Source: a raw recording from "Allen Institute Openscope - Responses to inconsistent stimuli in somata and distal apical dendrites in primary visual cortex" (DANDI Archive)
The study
Mice were habituated to repeating, consistent visual sequences; inconsistent events were then introduced over three or more sessions during two-photon imaging of primary visual cortex. Each mouse was imaged in one plane: cell bodies or distal apical dendrites of layer 2/3 or layer 5 pyramidal neurons.

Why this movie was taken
It is one of many recordings collected to compare responses to expected and pattern-violating stimuli across compartments and sessions; this excerpt was not chosen for what it shows. Awake head-fixed male, 87 days old, Rbp4-Cre_KL100;Camk2a-tTA;Ai93, on a running disc. One panel: GCaMP6f fluorescence (brighter when calcium rises), layer 5 cell bodies, 375 µm deep. Pixels 0.781 µm; 160 frames over 47.58 s, each averaging 9 raw frames (about 0.3 s), so faster changes are blurred. Motion-corrected by the authors, lightly smoothed, fixed contrast; may be rotated or mirrored. Gabor images A, B, C, D then grey, 0.3 s each, repeat every 1.5 s from 0.2 s; mean orientation varies between repeats. An inconsistent image replaces D at 14.6, 16.1 and 17.6 s. Running is 0-1 cm/s until about 30 s, then 3-7 cm/s; pupil diameter is about 0.31 mm until 8 s, 0.43-0.57 mm from 8 to 32 s, then 0.61-0.65 mm.

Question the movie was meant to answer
Does fluorescence of layer 5 cell bodies change during the sequences, at the inconsistent images, or with running and pupil size, and in which cells?

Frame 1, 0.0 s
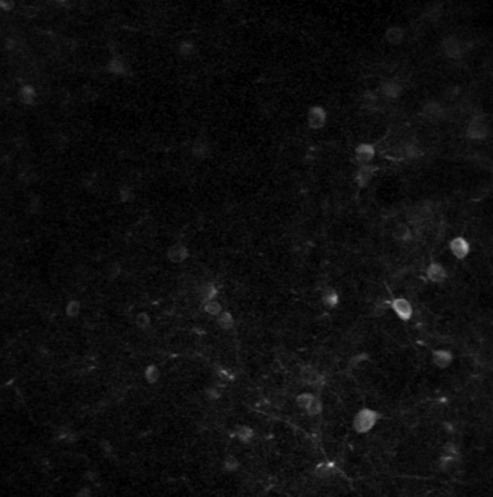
Layer 5 pyramidal neurons, the main output cells of primary visual cortex, are filmed here at their cell bodies. They combine visual input on basal dendrites with feedback reaching apical tufts near the surface, and send the result to other cortical areas and to targets such as striatum, superior colliculus and pons. When one fires, voltage-gated channels admit calcium, GCaMP6f brightens within tens of milliseconds, then fades over several hundred, so bursts should show better than single spikes. The experiment asks whether these cells follow the learned A-B-C-D order, respond when D is replaced, or instead track arousal and locomotion.

At this moment the mouse is still with a small pupil, a low-arousal state, and the first sequence is only just starting. A few dozen somata are visible, most of them dim. One neuron stands out as a bright cytoplasmic ring around a darker nucleus, the usual sign of nuclear exclusion of GCaMP, with thin processes leaving it; a large soma with a tapering process and a few neighbours are also bright. Short bright segments between somata are probably dendrites or axons crossing the plane. One frame cannot separate recent spiking from high indicator expression or better focus, so these intensities serve only as each cell's starting point.

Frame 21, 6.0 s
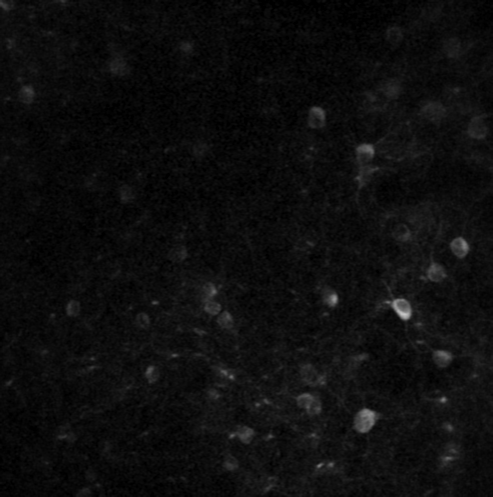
The bright ring-shaped layer 5 neuron fires a strong burst. At 4.2 s, around image D of the third sequence, its soma nearly doubles in brightness within one 0.3 s frame while dendrites above, beside and below it light up together, as expected if spikes backpropagate. Most of that dendritic signal is gone by 4.8 s, but the soma is still slightly raised at 6.0 s; in V1 layer 5 neurons generally, calcium events decay more slowly in the soma than in dendrites (PMC6974354). The burst comes in one of four sequences, so it is not a fixed response to D.

A thin, branched neurite low in the field is bright at the start, almost vanishes by 0.9 s and flashes again at 4.2 s, so it carries brief calcium events of its own; whether it is a dendrite or an axon is unclear. The neuron at the field's right edge brightens about 1.6-fold at 3.0 s, around the end of D, and then dims, again once rather than with every sequence.

Most other somata hold nearly steady while the mouse stays still with a small pupil. Single spikes and brief responses may be lost in the averaging, so weak visual responses are not excluded.

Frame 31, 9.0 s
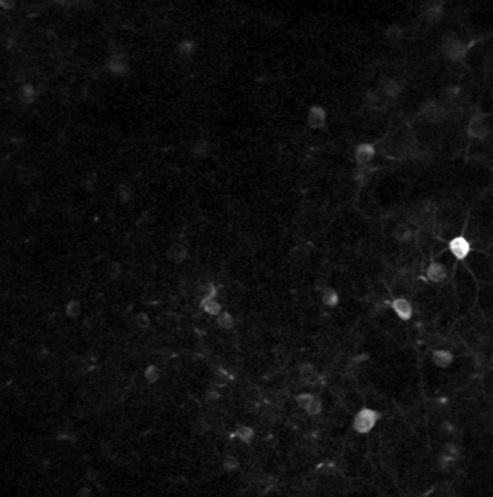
Two layer 5 neurons fire one after the other late in a sequence. The large tapering neuron goes first: at 8.7 s, around D, its soma brightens by almost half and several dendrites appear. The neuron near the right edge follows at 9.0 s, at the end of D or early grey, with a more than threefold somatic rise and dendrites visible far from the cell body. Spikes travelling back into the dendrites would explain these whole-cell signals; the adjacent soma changes little, so focus or a general brightness shift is unlikely.

A smaller, brief rise in the right-edge neuron at 7.5 s came at the same phase, but it was dim at 6.0 s, also during grey. Intermittent tuning to D, whose orientation varies, is possible. The pupil also widens from about 8 s, so arousal may have raised excitability; one repeat cannot separate these.

Other elements join in. The middle soma of the left-centre cluster rises from 8.1 s, an upper soma with a process above it brightens at 8.7 s, and dendrites light up from a short bright segment beside the right-edge neuron's dimmer neighbour. The ring-shaped neuron keeps dimming. Most other somata stay steady, so this is not a population-wide response.

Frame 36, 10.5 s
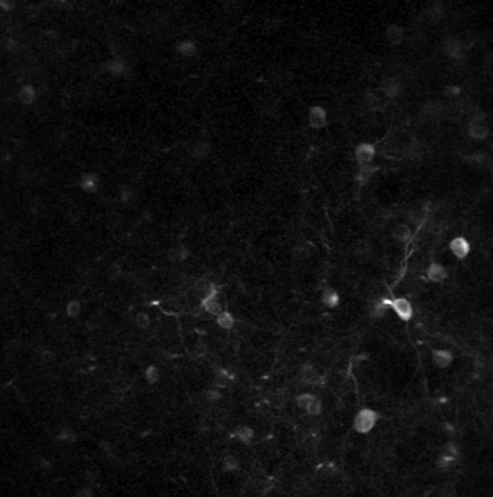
The right-edge neuron recovers from its burst: its dendrites lose most of their signal by 9.3 s, while the soma fades more slowly. Around the next image D it rises again, by about a quarter at 10.2 s with only faint dendrites, so it probably adds a few spikes at the same phase as at 7.5 and 9.0 s. Late-sequence drive of variable strength therefore looks more likely than a single chance burst.

By 10.5 s, late in D or early grey, other processes become active. Beside the ring-shaped neuron, a short thick process and dendrites running from it brighten sharply after a hint at 10.2 s, while that soma rises by only about 30%. The soma's own strong burst at 4.2 s left this process dim, so the process more likely belongs to a cell just out of plane, whose glow lies beside it; a modest response of the ring-shaped neuron itself is also possible. A branched neurite above the large soma also brightens.

On the left, a faint soma rises from 10.2 s, and a branched neurite and a small soma by 10.5 s. Most somata stay steady, so different sparse elements, perhaps sharing visual or arousal drive, are active on this repeat.

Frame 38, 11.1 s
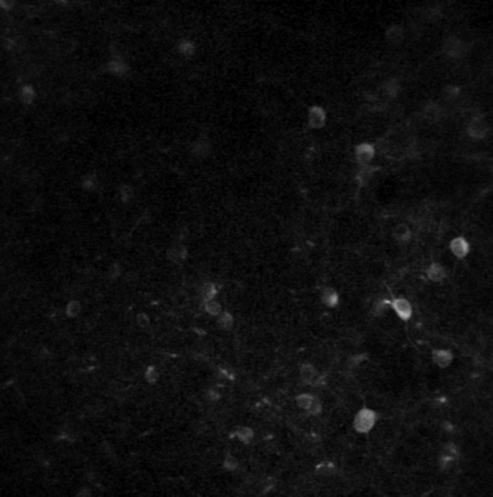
The sparse activity of the last repeat is dying away, probably as pumps and exchangers clear calcium and GCaMP6f releases it. The long dendrites above the ring-shaped neuron, the branched neurite above the large soma and the one on the left nearly all disappear between 10.5 and 10.8 s. The thick process beside the ring-shaped neuron fades more gradually through 11.1 s, as expected for less membrane per volume. That soma dims far less, so whether the process belongs to it remains unresolved. On the left, the faint soma and small soma that had risen also fall, which supports brief firing.

So many neurites brightening and fading together could reflect shared input, but a brief focus shift may contribute: by 11.1 s a rounder soma-like outline replaces the curved neurite left of centre.

Images A and early B of the next repeat evoke no clear somatic rise, while most cells stay steady and the right-edge neuron keeps fading. The widened pupil is not accompanied by a lasting, population-wide increase.

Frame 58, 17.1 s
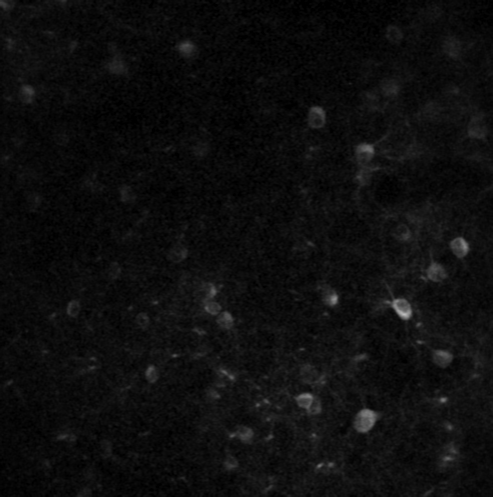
Layer 5 cells keep firing sparsely, and the first two inconsistent images evoke no population-wide response. The clearest candidate is one cell of a touching pair: it starts to brighten at 15.0 s, just after the first replacement, nearly doubles by 15.6 s, fades, and rises again more weakly from 16.8 s, after the second, while its partner barely changes. It was flat through all the consistent sequences before. Two trials cannot prove a violation response, and around the second replacement, at 16.2 s, a long oblique neurite low in the field also lights up and is gone by 17.1 s.

The right-edge neuron behaves differently. It rises around D and early grey at 12.0 s and, less, at 13.5 s, but responds little when D is replaced at 14.6 and 16.1 s. That fits a drive by D itself, although orientation and arousal still vary.

During consistent sequences an upper-left soma switches on at 11.4–11.7 s with thin dendrites below it, a low soma brightens briefly at 12.0 s and a small one near it at 13.2 s, and the large tapering neuron fires at 13.5 s. The thick process beside the ring-shaped neuron fades while that soma is unchanged, favouring an out-of-plane owner.

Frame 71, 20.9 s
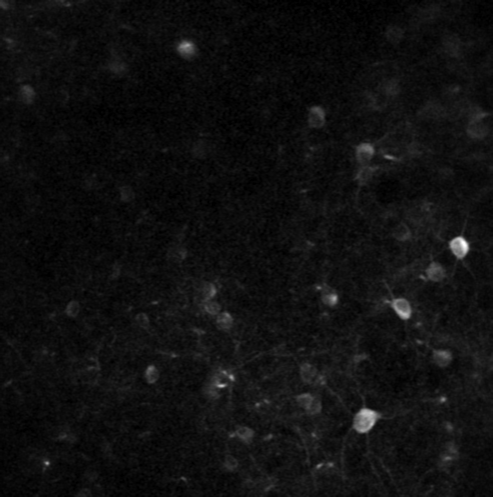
Layer 5 output stays sparse, but two cells burst strongly near the ends of sequences. The right-edge neuron is still dim at 17.7 s, then almost triples at 18.0 s, straight after the third replacement image, with dendrites lit. It rises again by about half at 19.5 s and nearly doubles by 20.9 s, both around D and early grey of consistent sequences. Firing with D replaced weakens the strict D tuning I favoured at 17.1 s; late-sequence or image-offset drive, or orientation, could explain all of these.

At 18.0 s an upper-left soma also brightens, with thin dendrites below it, peaking at 18.6 s, and a small soma nearby and a left soma rise too. These could be violation responses, but none stood out after the first two replacements; the small soma showed only a weak rise after the second. The brighter cell of the touching pair instead dims, weakening the case for a violation response there.

At 20.9 s the large tapering soma brightens and several of its dendrites appear, probably through backpropagating spikes. Processes left of it light up too. The mouse is barely moving, so locomotion is not needed for these bursts.

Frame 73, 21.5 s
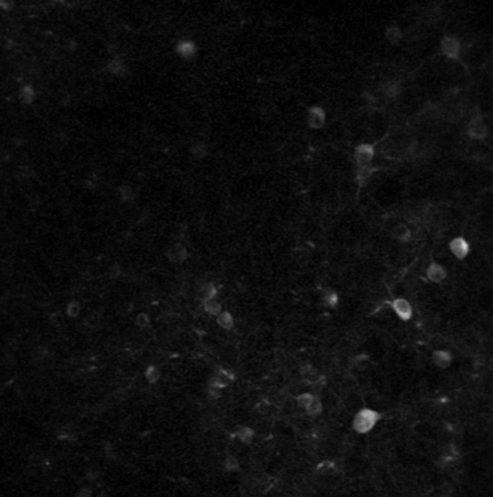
Layer 5 firing passes from one set of cells to another as a new consistent sequence begins. The large tapering neuron and the right-edge neuron recover from their bursts: most of their dendritic signal fades by 21.2 s while both somata stay bright, the right-edge one dimming by 21.5 s. This again fits faster calcium clearance in thin dendrites.

By 21.5 s, around image A or early B, a soma in the upper-right corner rises from near invisibility with thin dendrites leaving it, probably a brief burst. Processes left of and above the ring-shaped neuron also brighten, as at 10.5 s, but then late in the sequence. The left one now seems to join that soma, so the out-of-plane owner I favoured is less certain, although the soma itself does not rise.

A slight focus shift may sharpen some outlines. Most somata stay steady, arguing against a shared response to sequence onset.

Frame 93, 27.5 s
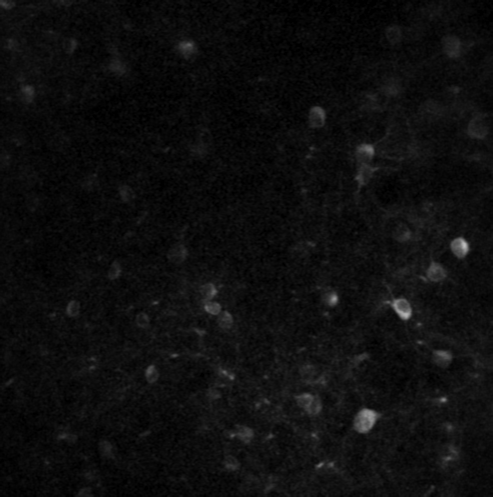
The right-edge neuron keeps answering late in the sequence, with a size that varies from repeat to repeat. It brightens by about half at 22.4 s and by two thirds at 23.9 s with little dendritic signal, then threefold at 25.4 s with dendrites radiating on several sides, each time around D and early grey. The next D adds almost nothing to its still-raised signal. Orientation or internal state may set the size more than the presence of its response.

Right after the 25.4 s burst several other cells fire within about a second. The middle soma of the left-centre cluster brightens by 25.4 s, then a left soma with a thin process below it, a small upper-left soma and a soma in the upper-right corner peak at 26.0 s, around A to B. A shared drive is possible, but one coincidence cannot show it.

By 26.3 s, around C, a thick process beside the right-edge neuron's dimmer neighbour and long dendrites spreading in several directions light up, strongest at 26.6 s and gone by 27.5 s. They converge on a short bright segment with a diffuse glow, the one that lit at 8.7 s. Neither that neighbour nor the ring-shaped soma rises clearly, so a cell just out of plane probably fired. The mouse is not running, so locomotion is not driving these events.

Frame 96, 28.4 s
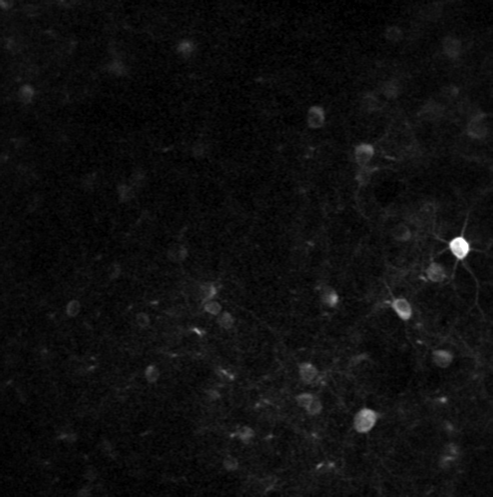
The right-edge layer 5 neuron bursts again after almost missing one repeat. Its soma dips at 27.8 s, begins to rise at 28.1 s, around D, then doubles at 28.4 s with dendrites on all sides, including a long branching one below, consistent with spikes backpropagating from the soma. This is again late D or early grey, strengthening its link to that phase in consistent sequences. The weak repeat before it suggests that orientation or internal state adjusts the response, and a delayed response to an earlier image is possible.

Earlier, around B to C, a different element fires: just below the left-centre cluster, a short bright segment with several branches lights up abruptly by 27.8 s, is stronger at 28.1 s, then loses its branches by 28.4 s while the thicker segment stays visible. Its branches converge there, so it may be the edge of a pyramidal cell just out of plane.

A soma above the touching pair also brightens, by about 40% between 28.1 and 28.4 s. Most others stay steady, so activity remains sparse before running begins.

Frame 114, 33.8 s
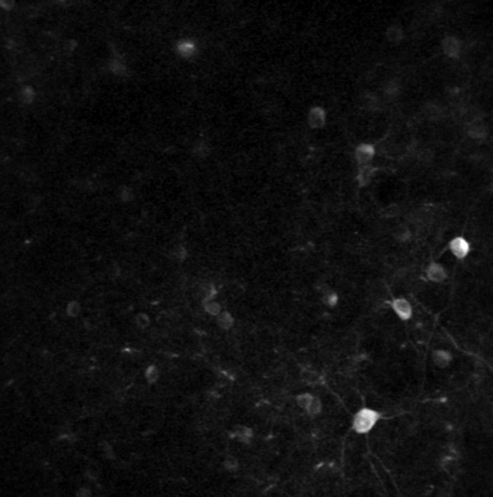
Layer 5 firing stays sparse as the mouse starts running at about 30 s and its pupil widens further from 32 s: most somata hold steady, so neither change brings a population-wide rise.

The right-edge neuron responds around D and early grey on every repeat here, by a third at 29.9 s, by half at 31.4 s, then more than twofold at 32.9 s with dendrites visible. Its late-sequence firing was therefore present before running; the larger response comes after the pupil widens, though one repeat cannot show that state caused it.

Below the left-centre cluster, the short bright segment and branches that lit at 27.8 s fire again at 29.9 s, with a second segment beneath, so the same out-of-plane cell is probably active. The upper-right corner soma active at 21.5 and 26.0 s fires again at 29.3 s, and an upper soma brightens at 33.2–33.5 s, around A to B.

By 33.8 s, around C, the large tapering neuron nearly doubles and several dendrites light up, as expected if its spikes backpropagate. Its 20.9 s burst came near D and grey without running, so neither that phase nor locomotion is required. A thick branching dendrite near the ring-shaped neuron also brightens without a clear parent soma.

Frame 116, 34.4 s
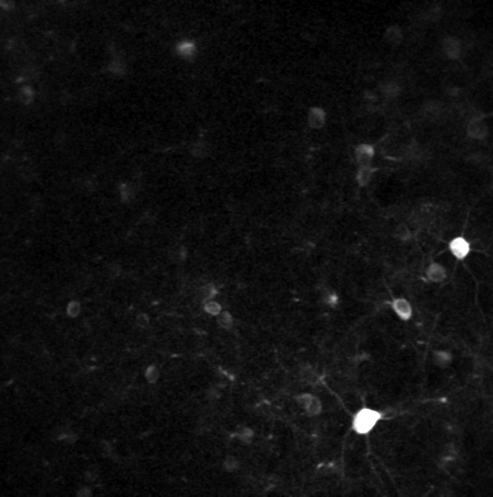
Two layer 5 neurons fire strong bursts in staggered order within a single consistent sequence, while the mouse runs. The large tapering neuron leads: its rise at 33.8 s was only the start, and by 34.1 s, around D, its soma is too bright for the display to show the nucleus and its dendrites are at their brightest. By 34.4 s those dendrites have dimmed although the soma remains saturated, again fitting faster clearance in thin branches.

The right-edge neuron rises only slightly at 34.1 s, then bursts by 34.4 s with dendrites radiating from it, again around D and early grey. It also responded on each of the four repeats before, two of them before sustained running, so running may enlarge this response rather than create it; clipping of the brightest pixels now hides its true peak.

The branching dendrite near the ring-shaped neuron fades, and that soma does not rise. One left-centre soma brightens by 34.4 s, although outlines elsewhere suggest a small focus shift. Most other cells stay steady, so the bursts are cell-specific.

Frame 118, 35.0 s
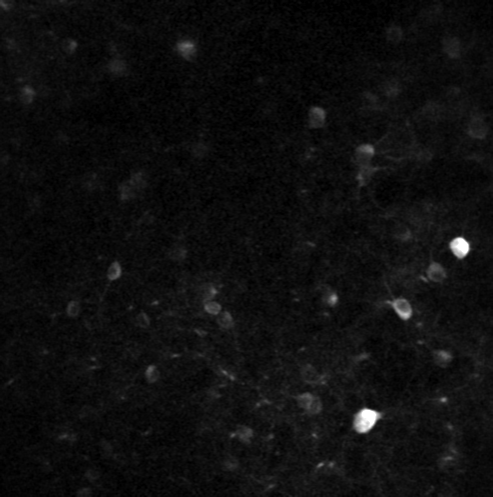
The two bursting layer 5 neurons recover while a third cell begins to respond. The large tapering neuron loses most of its dendritic signal by 34.7 s, during grey. The right-edge neuron still shows clear dendrites then, as expected from its later burst, and loses them by 35.0 s. Both somata remain very bright, so their calcium and indicator signals outlast those in the thin branches.

Other neurites flash at 34.7 s and are nearly gone by 35.0 s: one beside the right-edge neuron's dimmer neighbour, and a long one sweeping away from the ring-shaped neuron. Neither nearby soma rises with them, so cells out of plane are again likely sources.

On the left, a soma undetectable at 34.4 s is faint at 34.7 s and clear by 35.0 s, around image A or early B, with a thin process below. It probably fired, although other faint outlines also emerge, so a focus shift may contribute. Most cells stay steady despite running.

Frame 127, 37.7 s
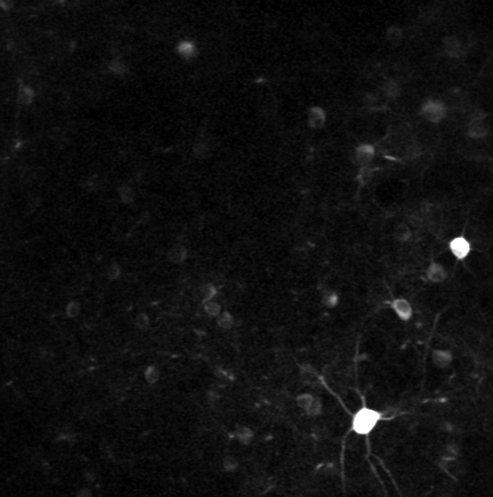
The large tapering layer 5 neuron fires its strongest burst so far, probably a dense train of spikes invading its whole dendritic tree. Its soma fades from 35.0 to 37.1 s, showing calcium recovery, starts to rise at 37.4 s and saturates by 37.7 s with branching dendrites lit on nearly every side. The burst began at the end of D or in grey and skipped the repeat before. With earlier bursts near C to D and D to grey, it may prefer late sequence, but only intermittently.

The right-edge neuron bursts by 35.9 s, near the end of D, fades, then bursts again at 37.4 s with dendrites lit, this time no later than the tapering neuron. It has now responded on five consecutive repeats during running, but it also did so on the two before, so locomotion is not needed for this regularity. Its dimmer neighbour also brightens by about 40% at 35.9 s.

By 37.7 s an upper-right soma and several neurites without clear parents also brighten. The left soma that rose at 35.0 s brightens again at 35.9–36.2 s and has then faded, supporting brief firing. The ring-shaped neuron and most others stay steady.

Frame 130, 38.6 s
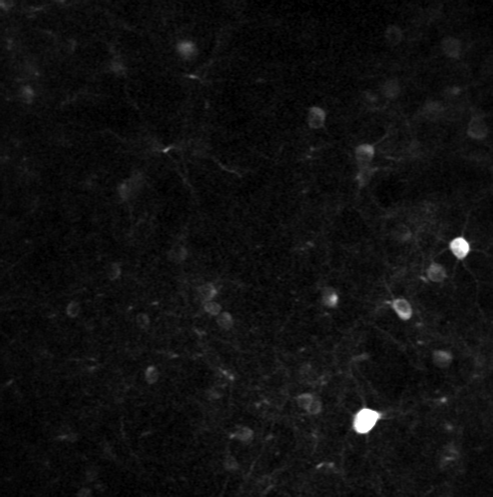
The large tapering layer 5 neuron recovers from its strongest burst, but slowly at first. Its dendrites stay bright from 37.7 to 38.0 s, into images A and B, before fading by 38.3 s and nearly vanishing by 38.6 s. Spiking therefore probably continued past the end of grey, or the calcium load was large enough to delay clearance. The soma stays saturated, hiding any early decline there. The right-edge neuron dims through 38.3 s, enough for its nucleus to show again, and at 38.6 s, around D, starts to rise once more as thin dendrites reappear. The upper-right soma has already faded by 38.0 s, supporting brief firing.

Activity also appears in the upper left. By 38.6 s, around D and after only a hint at 38.3 s, a short bright segment and several branches light up with no clear parent soma, probably dendrites of a cell out of plane. The same segment lit briefly at 26.3 s, so it belongs to a real structure that fires again. Another segment below the bright upper-left soma lights up without that soma rising, and a faint soma farther left brightens. Fine neurites also emerge elsewhere, so a small focus shift may contribute.

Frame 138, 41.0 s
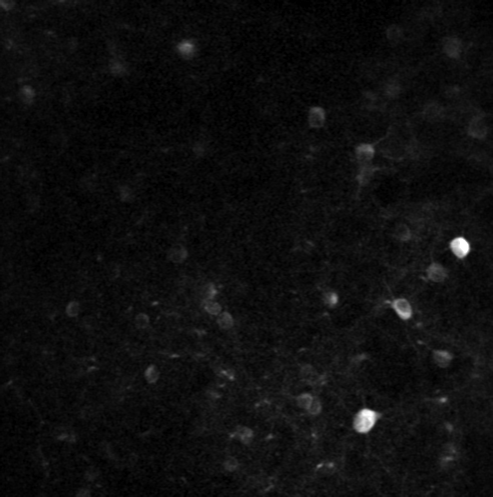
The right-edge layer 5 neuron fires around D on every repeat here. It bursts by 38.9 s with dendrites lit on several sides, fades through 39.8 s, then rises again: faint dendrites return at 40.1 s, around D, and its soma peaks at 40.4 s before the dendrites fade. That makes seven consecutive repeats during running and nine since 28.4 s. Because mean orientation varies between repeats, this regularity weakens orientation as an on-off gate. Running and the wide pupil may raise its gain, since it no longer falls back to its earlier floor between bursts, but the two cannot be separated here.

The large tapering neuron probably adds a few spikes by 38.9 s, when thin dendrites partly reappear, then recovers. Its soma stays saturated until internal contrast returns by 40.7–41.0 s, so it does not repeat its strong burst.

The upper-left branches vanish by 38.9 s, supporting a brief calcium event, and another long neurite there is lit from 39.2 to 39.5 s. The ring-shaped neuron and most other somata stay steady.

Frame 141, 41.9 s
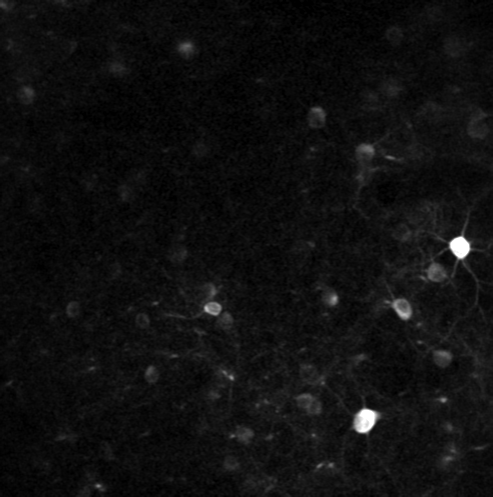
Two layer 5 neurons again burst in staggered order within one sequence, as at 34.1–34.4 s. The large tapering neuron starts first: thin dendrites reappear faintly at 41.3 s, around C, and strengthen at 41.6 s as its soma nears saturation, then both dim slightly by 41.9 s. Its earlier calcium had not fully cleared, so this is probably a modest added burst.

The right-edge neuron shows only a hint of dendrites at 41.6 s, then saturates by 41.9 s, around late D or early grey, with dendrites lit on all sides. This is its eighth consecutive response during running, extending a late-sequence response that was already regular before the mouse ran.

In the left-centre cluster, the middle soma goes from dim at 41.6 s to a bright ring at 41.9 s, with a neurite extending to its left, while its touching neighbours do not rise. Cell-specific spiking therefore explains it better than focus. Short neurites near the upper-right soma also flash; most other cells, including the ring-shaped neuron, stay steady.

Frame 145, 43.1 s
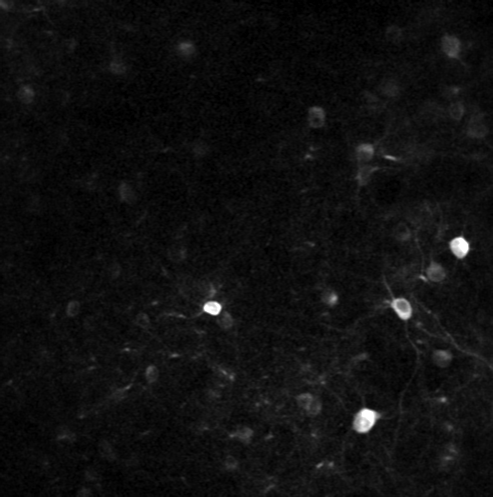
The bright ring-shaped layer 5 neuron begins to fire again, its first clear activity since its 4.2 s burst. A process below it appears by 42.5 s, and by 43.1 s, around D, dendrites joining the soma above, below and on its left are lit, the same branches that lit at 4.2 s, while its rim brightens by about a third. High resting fluorescence could mask a smaller somatic rise. The long branching dendrite on its right, bright by 42.8 s, still has no clear parent, and the short segment beside the right-edge neuron's dimmer neighbour lights up with it, as at 26.3 s.

In the left-centre cluster, the middle soma dims at 42.2 s, recovers, then jumps between 42.8 and 43.1 s, probably a stronger burst than its last, near C to D rather than D to grey. The upper-right corner soma rises by 42.8 s, around B to C.

The right-edge neuron's dendrites fade by 42.5 s while its soma recovers slowly, and the tapering neuron also recovers. Upper-middle and lower-left neurites flash at 42.2 and 42.8 s, but most somata stay steady.

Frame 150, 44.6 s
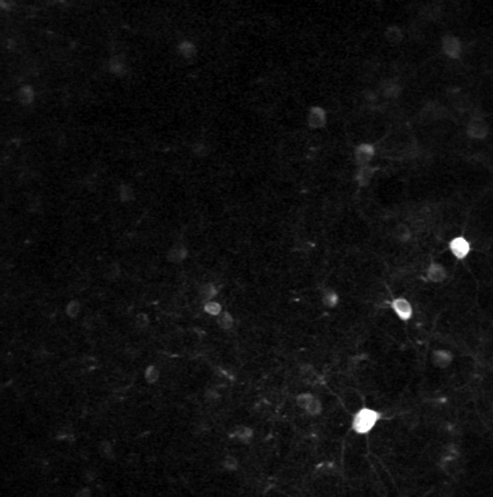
The ring-shaped layer 5 neuron fires a clear burst, its second after the one at 4.2 s and stronger. At 43.4 s, around late D or early grey, its soma becomes much brighter and the dendrites above, left and below it, including two long descending branches, light up together, as expected if spikes backpropagate. Both bursts came around D, but the many repeats between passed without one. Most of that dendritic signal is gone by 43.7–44.0 s, while the soma fades slowly and its darker nucleus stands out again.

The right-edge neuron responds at the same phase, its ninth consecutive repeat during running, with dendrites visible at 43.4–43.7 s. Faint dendrites return by 44.6 s, around D, probably the start of the next response. The large tapering neuron dims until 43.7 s, recovers slightly as faint dendrites appear by 44.3 s, then brightens strongly with branches lit on several sides at 44.6 s, again leading late in the sequence.

The middle left-centre soma decays steadily to 44.3 s, supporting a brief burst. A dim soma above that cluster rises at 43.4–43.7 s, and an upper soma at 44.0 s; both then fade. Most others stay steady.

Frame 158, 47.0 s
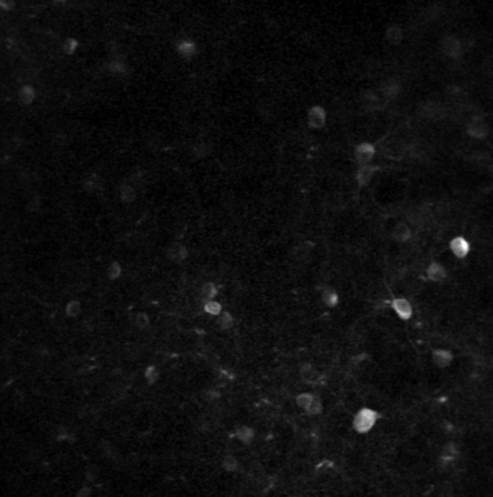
A left soma fires, probably a brief burst of spikes: it doubles by 45.2 s, around A, is a clear ring with a thin process below it by 45.5 s, and then fades slowly. It is the cell that fired at 26.0 and 35.0 s, at the same early phase, which hints at an early-sequence preference that most of its neighbours lack. The long branches spreading between it and the left-centre cluster at 45.5 s are not its own; they converge on the short bright segment that lit at 27.8 and 29.9 s, so an out-of-plane cell probably fires too. They are gone by 45.8 s.

The right-edge neuron completes a tenth consecutive response during running, with dendrites still lit at 44.9 s. Around the next D and early grey it responds again, more weakly: its soma rises by about a fifth at 46.4 s as dendrites reappear, then fades. The tapering neuron recovers without bursting again.

The middle left-centre soma rises again at 44.9 s with a neurite on its left, then decays. A far upper-left soma, active at 18.3 and 26.0 s, emerges from 45.2 s, probably a modest response. Most others stay steady.

